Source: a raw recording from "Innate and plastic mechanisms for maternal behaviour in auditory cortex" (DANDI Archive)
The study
Pups away from the nest emit ultrasonic distress calls, and adult females may retrieve them. The authors imaged calcium in excitatory or inhibitory neurons of the auditory cortex of mothers, pup-naive virgins and virgins co-housed with a mother and litter, while playing tones, pup calls or calls morphed in tempo. The aim was to ask how much of the cortex's sensitivity to pup calls is innate, and how experience and oxytocin shape it.

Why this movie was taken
It samples a pup-experienced (co-housed) virgin female, mouse EV86 (C57BL/6), right auditory cortex in vivo, during pup calls with changed intervals between syllables. Sound times are not stored. Two-photon imaging of a calcium indicator (name not recorded) in excitatory neurons; a cell brightens as calcium rises with firing. One grey panel, 230 frames about 0.26 s apart, 0 to 58.62 s, excerpted from raw frames 364-597 of 1220. Each frame is a centred running mean of 5 frames (1.3 s), which blurs fast changes, with slight smoothing. Contrast is fixed; motion and bleaching are not corrected. Fine flicker is photon noise. Scale is not recorded; the view may be rotated or mirrored.

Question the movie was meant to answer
Do excitatory cells change in brightness while morphed pup calls are played, and if so which cells, when and for how long?

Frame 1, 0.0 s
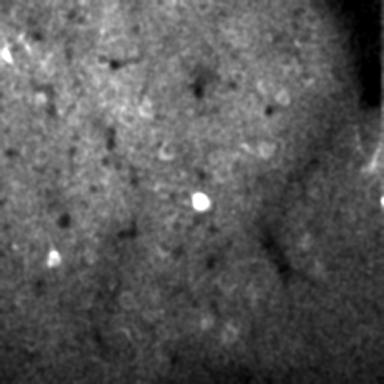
Excitatory neurons in this patch of auditory cortex carry a calcium indicator, so each cell's brightness is a running readout of its firing. Action potentials open voltage-gated calcium channels, calcium enters and binds the indicator, and pumps and exchangers then clear it, usually over a second or so. Sound reaches these cells through auditory thalamus and neighbouring cortical cells, while local inhibition, unlabelled here, limits how many fire. The experiment asks whether pup calls with altered syllable spacing drive them in a virgin that has lived with pups.

At this moment most cells look quiet. Several somata are faint rings, their cytoplasm holding indicator around a darker nucleus, barely above the diffuse glow of the neuropil, the mesh of dendrites and axons. A few cells stand out, above all one round, evenly filled, saturated soma. It may be firing strongly, but a filled nucleus often goes with indicator overexpression or poor health, so a single frame cannot decide. Another bright cell tapers into a short process, as pyramidal neurons do. Small dark spots and branching gaps are probably blood vessels, which lack indicator; the large dark margin is perhaps the shadow of a surface vessel. Only change over time will identify active cells.

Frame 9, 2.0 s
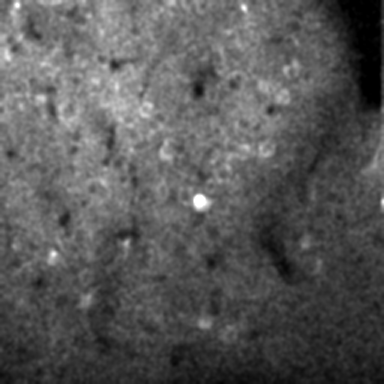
Several neurons probably begin firing near 1.5 s, just as cells that were bright at the start clear their calcium. A profile just below a small vessel, a soma farther below it and compact structures at the edge of the field all start to rise between about 1.3 and 1.5 s and are plain by 2.0 s. The tapering pyramidal-like neuron stays bright until about 1.3 s and then dims, and the saturated soma also begins a slow decline. Onsets within a second beside independent declines fit separate cells loading and clearing calcium.

A shift in depth explains this poorly. Quiet ringed somata and the vessel gaps keep their pattern, apart from the small gap that the new bright profile partly covers, and the tissue slides sideways by less than a tenth of a soma's width. Shared input could have recruited the new cells together, but without sound times a call cannot be credited. Most ringed somata stay quiet, so any response is sparse.

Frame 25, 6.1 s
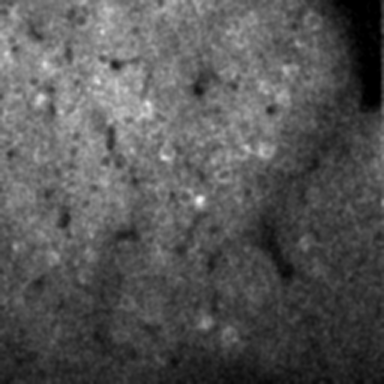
The neurons that were bright at the start keep clearing calcium, while a few neurons or dendrites fire briefly around 4 s. The saturated soma dims smoothly, losing nearly half its brightness above the surroundings by 6.1 s, a slow decline that suggests a long burst or indicator near saturation earlier. The soma farther below, first plain at 2.0 s, fades over the same seconds. Ringed somata and vessel gaps keep their pattern, so clearance explains these declines better than drift.

A thin process, probably a dendrite, lights up near 4.1 s, fades by 4.9 s and is gone by 5.4 s. A second short segment at the upper edge and a spot near the opposite margin brighten with it, and the profile beneath the small vessel flares again. Dendrites take up calcium during synaptic input or back-propagating spikes, so near-synchronous input to a few cells is likely. A momentary jolt is less likely, because the tissue barely moves at that time. Most ringed somata hold steady, suggesting no strong, widespread response to any call played here.

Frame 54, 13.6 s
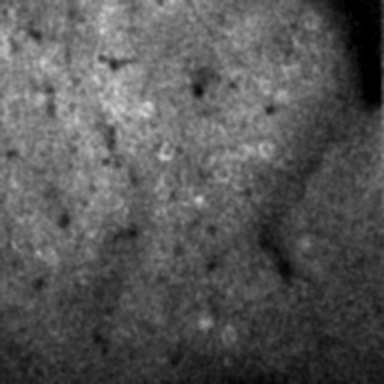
A neuron probably has a brief dendritic calcium event near 8.7 s, one of the clearest so far. Short, thin processes light up on both sides of the dark vessel-like gap in the upper cortex, with another at the upper edge, and the pair beside the gap is gone by 9.7 s. Nearby ringed somata and vessels barely change, so a shift of the plane explains this poorly. The processes may be branches of one pyramidal neuron whose soma lies out of plane, with calcium entering through back-propagating spikes or a local dendritic spike, but separate neurons are possible.

The once-saturated soma has less than half its initial brightness above the surroundings by 8 s, pauses until 9.7 s, then falls to a dim remnant by 11.0 s. Calcium clearance is the simplest reading, the pause perhaps reflecting a few further spikes. The tissue slides sideways slightly near 11 s, by far less than a soma's width, which cannot account for the decline. Most ringed somata show no clear, sustained response.

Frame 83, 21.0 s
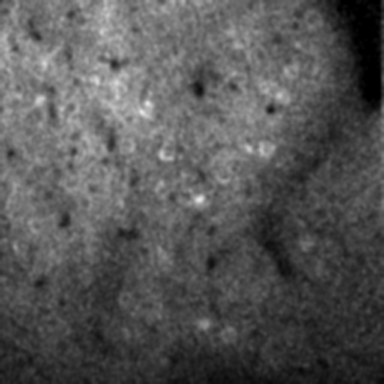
Two neurons or their processes probably fire together near 16.1 s, the most convincing activity so far. A tapering profile, perhaps a pyramidal soma with the base of its dendrite, lights up below a dark vessel gap. It was absent at 14.8 s, is dimmer by 17.4 s and leaves only a faint trace afterward. That quick rise and slower fall fit calcium entry with spikes followed by clearance. A compact structure nearer the edge of the field brightens with it and fades by 18.4 s. The adjacent vessels and the ringed somata farther up largely hold their shape, so a plane shift explains this less well, though a brief local one remains possible.

Shared input could have synchronised the pair, but without sound times a call cannot be credited. Single bright points at 14.8 and 17.4 s are too isolated to interpret. From about 20 s a small central soma brightens, and by 21.0 s it stands clearly above its surroundings while the rings and vessels around it hold, so firing is likelier than drift. Most ringed somata stay steady, so any response here is sparse and brief.

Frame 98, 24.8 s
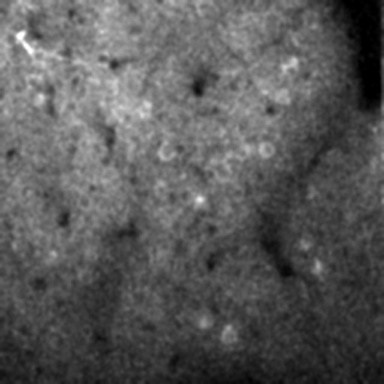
At least two neurons probably fire together near 22.3 s, now the clearest activity in the movie. A soma low in the field, a faint ring at 21.0 s, fills with signal by 22.3 s and settles back toward a ring by 24.8 s. A cell beside the end of the dark vessel gap emerges at 21.5 s, peaks with it and fades over similar seconds. Each has a dim neighbouring soma that stays nearly constant, so a plane shift fits poorly; the fast rise and slower decay fit a burst of spikes, then calcium clearance.

Other elements follow in turn. Short processes in the upper cortex, a process at the edge of the field beyond the long vessel gap and a soma on the opposite side light up around 23.0 to 23.6 s. The small central soma, already raised, climbs further to a peak near 23.8 s and dims by 24.8 s, so it probably joins them. A dendrite-like process then flares by 24.8 s, trailing a thinner, dimmer extension. This staggering suggests sparse, shifting activity rather than one population response, though calls could still have triggered parts of it.

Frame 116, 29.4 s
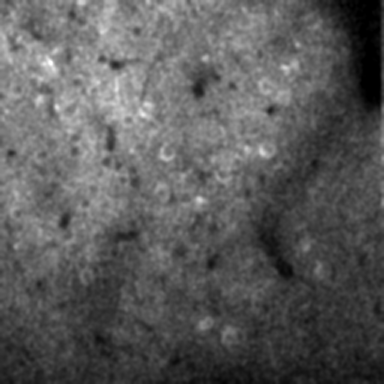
A dendrite-like process in the upper cortex probably holds high calcium for about 3 s, then clears it. Its thick segment stays bright from 24.8 to 27.1 s, is a remnant by 27.9 s and is gone by 28.7 s. Its thin extension, traceable past the small vessel gap with a bright point along it at 26.4 s, is already lost by 27.1 s. Thin branches have more membrane per volume and can extrude calcium sooner, but they also hold less indicator and drop below detection first. The long plateau suggests repeated spikes or a sustained dendritic event; vessels and quiet rings keep their pattern, so drift is unlikely.

A ringed pair of somata near the dark margin brightens at about 24.5 s and stays raised to 29.4 s, one of the few ringed groups to respond, and its length implies continued firing. The neuron beside the vessel end decays to a faint ring, consistent with the earlier burst, and the small central soma also dims. By 29.4 s another short process brightens near the first, and the neuropil starts to glow slightly more across the patch, as it would when many axons and dendrites become active together.

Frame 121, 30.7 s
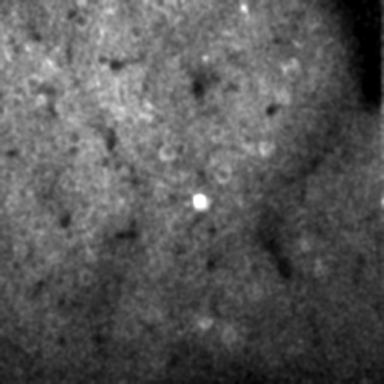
A strong burst probably drives the small central soma, while the surrounding network briefly becomes more active. The soma goes from a faint spot at 29.4 s to a saturated profile by about 30.2 s and then holds; averaging stretches even a sudden calcium step into a ramp of about this length. A spot at the opposite edge of the field brightens with it, as do one at the upper edge and short processes in the upper cortex. The neuropil glow also rises by about 5% near 29.7 s and falls back by 30.7 s. Neuropil reports pooled activity of many axons and dendrites (PMC5519560), so this suggests shared input.

The ring beside the central soma and the vessel gaps keep their pattern, so movement into focus is unlikely. The soma sits where the saturated cell was at the start and is probably the same neuron. Having dimmed almost to the background in between, it is not simply bright from excess indicator, although display saturation hides its nucleus. A call, a movement or spontaneous activity could each have triggered this.

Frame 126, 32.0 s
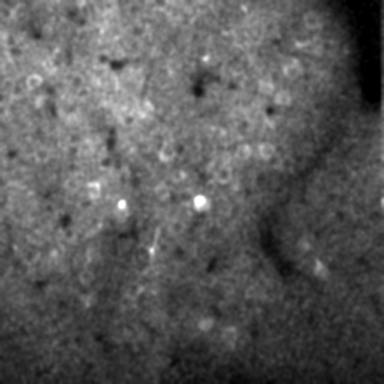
Several neurons probably become active one after another within about a second. A compact profile above the short vessel gap appears at 31.0 s and saturates by about 31.5 s. A thin, probably dendritic process with a bright swelling follows from 31.2 s, and a nearby ringed soma lights unevenly by 31.7 s. The cell beside the end of the long vessel gap also brightens from 31.2 s while its dim neighbour barely changes. It is probably the cell that fired near 22.3 s, which makes renewed spiking its likeliest explanation.

The staggered onsets fit neurons crossing threshold at different moments as input builds, perhaps through recurrent excitation between neighbouring pyramidal cells. Movement is a poor alternative, because the quiet rings and vessel gaps away from these cells keep their pattern and the tissue scarcely moves. The saturated central soma has begun a slow decline, the expected course of calcium clearance after its burst, though saturation hides modest changes. A shared call-driven input is possible but untestable without sound times.

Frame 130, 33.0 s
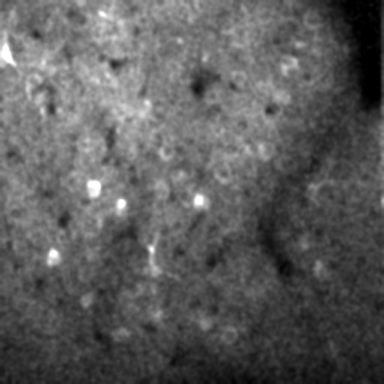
Population activity probably builds in this patch, as more excitatory neurons fire within a second and the neuropil brightens with them. A pyramidal-shaped soma at the tissue edge nearest the ringed cells emerges at about 32.5 s and is intensely bright by 33.0 s, its taper suggesting the base of a dendrite. The unevenly lit soma fills to saturation over the same frames, and a faint soma farther down follows by 33.0 s. A branched process appears across the long vessel gap, and the thin process gains a lower segment and side branch, as if calcium now reveals more of that neuron.

The tissue slides sideways by less than a tenth of a soma's width, so the animal may have moved and a small change of depth is possible. It would mainly affect thin processes, since somata about 10 µm across change little in brightness over a few microns (PMC7318612). Quiet rings and the main vessel gaps remain recognisable, and cells already active are not replaced. The central soma and the neuron beside the vessel end dim, fitting clearance. Movement, arousal or a call could have recruited this group.

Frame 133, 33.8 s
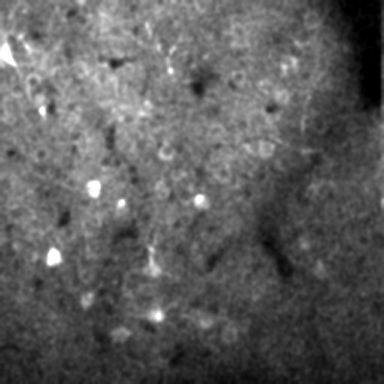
Recruitment probably continues, with somata and fine dendrites filling with calcium across the patch. The soma that was emerging last time saturates by 33.5 s and then holds. Lower in the field, another soma rises from a faint spot to a bright core with fine processes on both sides by 33.8 s, and a fainter cell beside it brightens with it. These rises take about a second, no longer than the averaging, so the underlying calcium steps were probably abrupt. The side processes are probably its proximal dendrites, filled by back-propagating spikes.

Thin segments also light up in the upper cortex and near the dark margin, probably dendrites of other active cells, while the branched process across the long vessel gap fades. The thin process now widens into a triangular base with side extensions, probably a pyramidal neuron whose soma is filling with calcium after its dendrite became bright. Vessels and quiet rings stay in place, and the tissue moves sideways only slightly, so activity explains the somata better than a new depth. Most ringed somata still show little response, so recruitment is selective.

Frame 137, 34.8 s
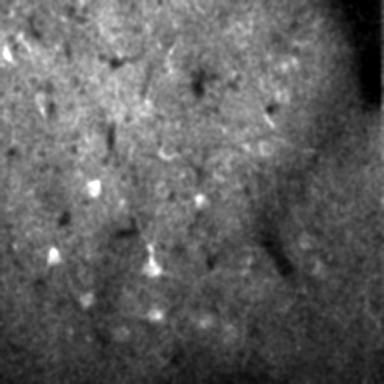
The population event probably nears its height, with one pyramidal neuron still gaining calcium as earlier cells begin to clear theirs. The triangular base becomes a bright, full soma from about 34.3 to 34.8 s, joined to a thick process that is probably its apical dendrite. Soma and dendrite brighten together, as back-propagating spikes would cause. The neuropil is now about 8% brighter than in the quiet early period, so many unseen axons and dendrites are probably active too.

Over the same second, the soma just below it dims and loses its fine side processes, the small bright cell above the short vessel gap fades almost away, and the pyramidal-shaped soma at the edge of the field shrinks. These cells fired at different times and now decline at different times, which fits separate calcium transients. A plane moving away and back would hide the first cells to appear last, whereas the small cell that lit first is also among the first to fade. A short process brightens beside a small upper vessel, perhaps another active dendrite. Quiet rings and vessels largely keep their pattern. A shared trigger is likely, but whether it was a call is unknown.

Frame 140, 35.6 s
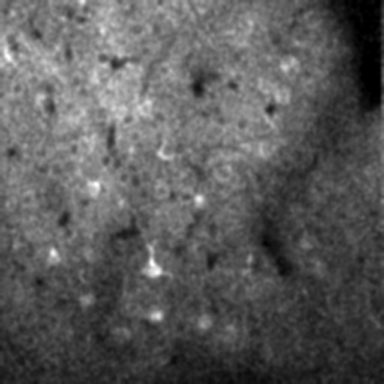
The population event probably begins to subside, as neurons that fired earlier clear their calcium. The two bright somata farthest from the long vessel gap shrink and dim steadily, the soma at the edge of the field thins to a sliver, and the processes beside the upper vessels fade. The neuropil glow peaks near 35 s and has lost about half its rise by 35.6 s. Declines in cells and neuropil together fit the end of shared excitation, perhaps helped by local inhibition, which is unlabelled here.

The pyramidal neuron below the short vessel gap behaves differently. It peaks near 35.1 s and stays bright, its dendrite thinning slightly as a fine side process, probably a basal dendrite, becomes clearer. It was among the last cells to fill, so its later peak is expected. Short processes beside the long vessel gap also brighten near 35 s, probably dendrites of cells still active. Quiet rings look a little clearer as the bright cells fade, but they and the vessels keep their positions, so a large slide in depth is not needed.

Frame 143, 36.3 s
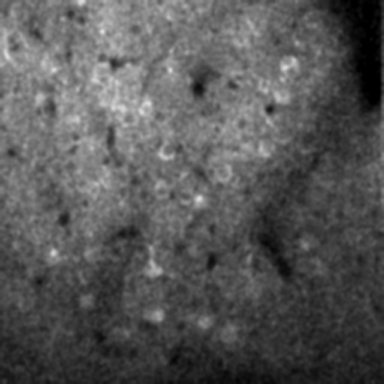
Calcium is probably being cleared across the patch as the population event ends. One of the two somata already dimming, above the short vessel gap, loses its bright core by 36.1 s and merges into the neuropil by 36.3 s; the other, at the edge of the field, shrinks to a point. The neuropil glow falls back to its earlier level over the same second, so cells and surrounding processes quieten together. Ringed neurons around dark nuclei stand out more against this dimmer background.

The pyramidal neuron below that gap holds until 35.8 s, then dims in soma and apical dendrite together while keeping its outline. That preserved outline fits clearance better than loss of focus, which would blur the cell. The tissue also slides back slightly toward its earlier position, so any movement that accompanied the event may be ending too. The ringed pair near the dark margin stays raised, an exception to the general decline. The small central soma remains faintly visible, and no neuron shows a convincing new onset.

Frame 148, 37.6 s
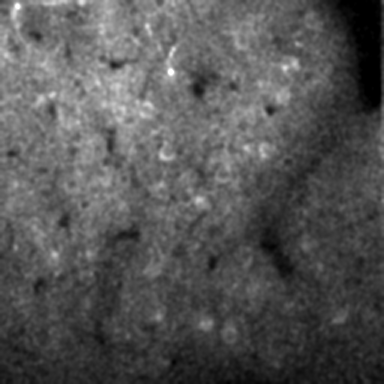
A neuron in the upper cortex probably has a dendritic calcium event, one of the clearest single events since the population activity subsided. A compact swelling beside the rounded vessel gap, only a faint spot until 36.6 s, brightens from 36.9 s and saturates by about 37.4 s, while the short process rising from it strengthens too. By 37.6 s a second thin process nearby points toward the same swelling. The swelling may be an apical trunk seen end-on where it branches, with back-propagating or local dendritic spikes admitting calcium. The adjacent vessel gaps largely keep their outlines, which favours calcium entry over movement.

Processes at the edge of the field nearest the ringed cells and an elongated profile near the opposite edge brighten over the same second, so a few other neurons probably fire with it. The swelling also lit during the population event around 34 s, which suggests the same dendrite has been recruited again. The pyramidal neuron below the short vessel gap fades to a smudge by 37.1 s, as expected from clearance, and the central soma dims. No widespread response accompanies the dendritic signal.

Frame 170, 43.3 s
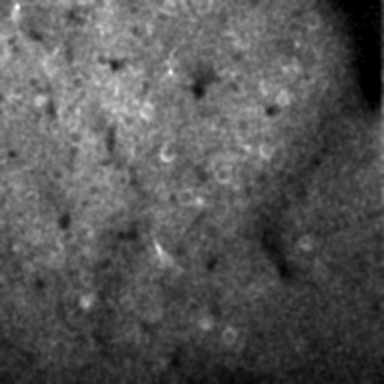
Several neurons probably fire again at about the same time, after a few quieter seconds. The dendritic swelling beside the rounded vessel gap dims by 38.7 s, while still joined by two converging processes, and is only a faint point by 40.4 s, a decline that fits calcium clearance. A process at the edge of the field is lost over similar seconds. At 43.3 s both reappear, just as a tapering profile lights up below the short vessel gap and a low soma, already flickering from about 40 s, brightens.

The taper repeats the shape and position of the one that lit near 16.1 s. It lies beside, not on, the dendrite of the pyramidal neuron active around 35 s and was dark during that cell's event, so it probably belongs to a different neuron. The vessel gaps and quiet rings keep their pattern between 42.2 and 43.3 s, which favours shared input over movement.

Smaller events come in between: a process across the rounded gap, about where one lit near 8.7 s, peaks near 38.7 s, and a spot beside a ringed soma peaks near 39.9 s. Any call response here remains sparse.

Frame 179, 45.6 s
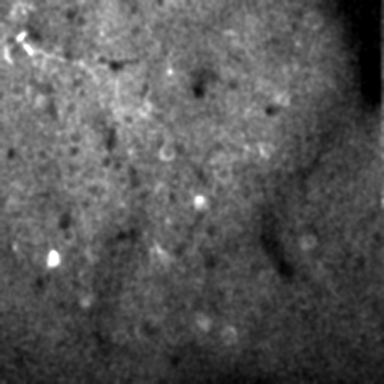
Two somata probably fire first, and one neuron's dendrites then fill with calcium. From about 44.0 s the soma below the oval vessel gap brightens and the central soma follows; both are intensely bright by 45.1 s and stay so to 45.6 s. Their rises take about a second, the length of the averaging, so the calcium steps were probably abrupt. The central soma also saturated at the start and near 30 s, which makes renewed bursting likely. The tapering profile fades to a smudge over the same frames, fitting clearance.

The dendritic event follows. Short segments near the upper edge are faint at 44.8 s, stronger by 45.1 s and saturated by 45.6 s, with a thin branch now traceable toward the small upper vessel gap. They have the shape and position of the process that flared from 24.8 s, so the same dendrite has probably fired again. Vessels, dark holes and quiet rings hold steady, favouring back-propagating or local dendritic spikes over drift. The swelling beside the rounded gap, lost by 44.5 s, returns too, perhaps through shared input. Any call-driven activity still looks confined to few cells.

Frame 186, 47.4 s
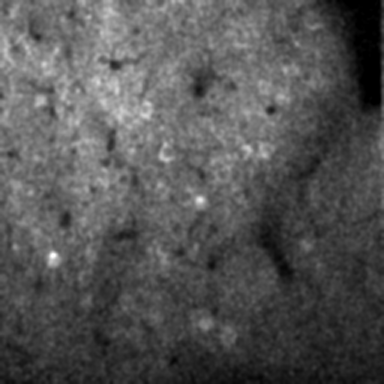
The dendrite and somata that fired near 45 s probably clear their calcium. The thick segments near the upper edge stay bright to 46.1 s. Their thin branch and the swelling beside the rounded gap are then lost by 46.6 s, and the last segment thins away by 47.4 s. A thin branch fading before its thicker parent repeats the order seen in the earlier event, and fits clearance, although a thin branch also drops below detection sooner.

Movement is unlikely here. Around 46 s the quiet rings, the crescent-shaped soma and the vessel gaps match their average appearance unusually well, so the tissue is close to its usual position while the dendrite dims. The saturated soma below the oval vessel gap declines more slowly and is still bright at 47.4 s, perhaps because a soma clears calcium more slowly than a thin process or because it went on spiking. The tapering smudge and a low soma also fade, the central soma dims, and no neuron shows a fresh call-like onset.

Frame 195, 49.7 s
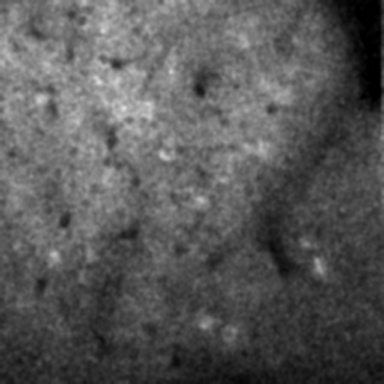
Calcium first finishes clearing from two somata, the tissue then jolts briefly, and one neuron probably fires. The soma below the oval vessel gap and the central soma are both dim by 48.6 s, completing declines that began about 2 s earlier, so clearance is the likelier cause.

Between about 48.6 and 49.7 s the tissue slides sideways and back, by roughly a tenth of a soma's width, with rings and vessel gaps blurring together. Such a jolt probably reflects a movement of the head-fixed animal, and a small change in depth may accompany it. It is brief, and the pattern is nearly restored by 49.7 s.

The elongated cell beside the end of the long vessel gap behaves differently. It is faint at 48.6 s and keeps brightening to 49.7 s, while the jolt is ending. It is probably the cell I credited with firing near 22.3 and 31.2 s, so renewed spiking is plausible. A dim neighbour blurs during the jolt but does not brighten in the same way. The movement itself could have recruited the cell. No widespread call response appears.

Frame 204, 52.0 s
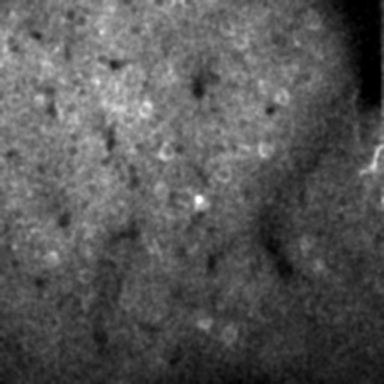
Two structures probably become active after the jolt, while the tissue settles. The central soma brightens from 50.7 s and is strongly bright by 51.7 s, as it has done several times already. Its neighbouring ring and the vessel gaps change little between 50.7 and 51.7 s apart from a small sideways shift, so another burst is likelier than refocusing. The rings and the crescent-shaped soma sharpen mainly as that shift ends.

At the edge of the field, an angular process with a side branch, probably a dendrite, is absent at 50.7 s, faint at 51.2 s and saturated by 51.7 s. It lies where a process was bright at the start and again near 23.3 s, when no jolt occurred, so this is probably a repeat of its calcium events. A thin process is easily affected by depth, however, and a small axial shift cannot be excluded so soon after the jolt.

The elongated cell beside the vessel end fades mainly between 50.7 and 51.2 s, as expected from clearance after the suspected burst. Most ringed somata show no transient.

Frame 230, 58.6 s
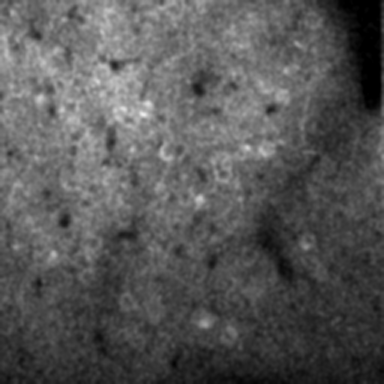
One neuron probably fires a burst near 54.3 s, among the movie's clearest activity. The soma below the oval vessel gap is dim at 53.0 s, saturated by 54.3 s, clearly weaker by 55.3 s and a small faint spot by 58.6 s. Fast filling followed by slower decline fits spike-driven calcium entry, then clearance. The adjacent oval gap and the crescent-shaped soma change little during the onset. This is probably the cell that fired around 44 s.

The central soma is also raised from 53.0 to 55.3 s and then fades gradually to 58.6 s, so the two cells may share some input. The angular dendrite at the edge fades over the first seconds, through clearance. A tiny spot beneath the short vessel gap, seen at 55.3 and 56.3 s, lies where a profile lit near 2 and 4 s, so it is probably the same structure firing again. By 58.6 s thin processes near the dark margin faintly reappear where they were visible at 33.8 s, without the bright somata of that moment.

Quiet rings and vessels keep their pattern, so slow drift is not evident. Activity remains sparse, and without sound times no burst can be tied to a call.

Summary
Excitatory neurons in this patch of auditory cortex report spiking through calcium: spikes open calcium channels, the indicator brightens, and pumps then clear the calcium. Outside one busy period, activity was sparse. Most somata stayed dim rings around dark nuclei, while a few neurons or dendrites brightened for one to several seconds. Clear examples are a pair near 16.1 s, a low soma with the cell beside the long vessel gap near 22.3 s, a dendrite from 24.8 to 27.1 s, and the soma below the oval vessel gap near 54.3 s.

The main event ran from about 29 to 36 s. The central soma fired first, other somata and dendrites were recruited over the next 5 s, and the neuropil brightened across the patch, by about 8% at its peak near 35 s. All then declined together. Quiet rings and vessel gaps kept their pattern and the tissue moved sideways by less than a tenth of a soma's width, so calcium explains this better than a change of depth, although a small axial shift between 32 and 35 s remains possible. A smaller group fired from 43 to 46 s. The only marked jolt came near 49 s. By 58.6 s the patch was mostly quiet, with no clear lasting change.

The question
The movie answers partly. Some cells and dendrites clearly change brightness, most of them between 31 and 35 s, with other groups near 2, 4, 22 to 25, 37 to 38 and 43 to 46 s. Single events usually rise within about a second, the length of the averaging, stay above half their peak for 1.5 to 4 s and fade over a few more. Most ringed somata show no clear transient, apart from a ringed pair near the dark margin that stayed raised from about 24.5 s until about 40 s. Weak responses could be missed.

Whether the calls caused any of this is not answered: sound times are missing, and one animal without a matched comparison cannot reveal effects of experience or call tempo. Movement or arousal could also have produced the 29 to 36 s event.

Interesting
1. The same structures fire repeatedly in changing company. The central soma and the soma below the oval gap are bright together at 0.0, 45 and 54 s, but start about 3 s apart in the main event. The upper dendrite that flared at 24.8 s fires again, with the same branches, at 45.6 s. They could be members of overlapping ensembles. Moderate confidence in recurrence, low in ensembles. Test with longer recordings and known sound times.

2. Dendrites brighten without a visible soma, notably at 24.8 to 27.1 s and 45.6 s. Their somata may lie out of plane. In layer 5 cells of visual cortex, nearly all tuft events were also seen in the soma (PMC6974354), which favours spikes of the whole cell over local events. Moderate confidence in activity, low in mechanism. Test by imaging soma and dendrite together at faster rates.

3. Neuropil and somata rise together from 29 to 36 s. Neuropil signals pool the activity of many axons and dendrites (PMC5519560), so a broad change in input or state probably recruited the cells. Moderate confidence. Test by recording movement, pupil and sound times, with a calcium-independent marker to exclude depth changes.

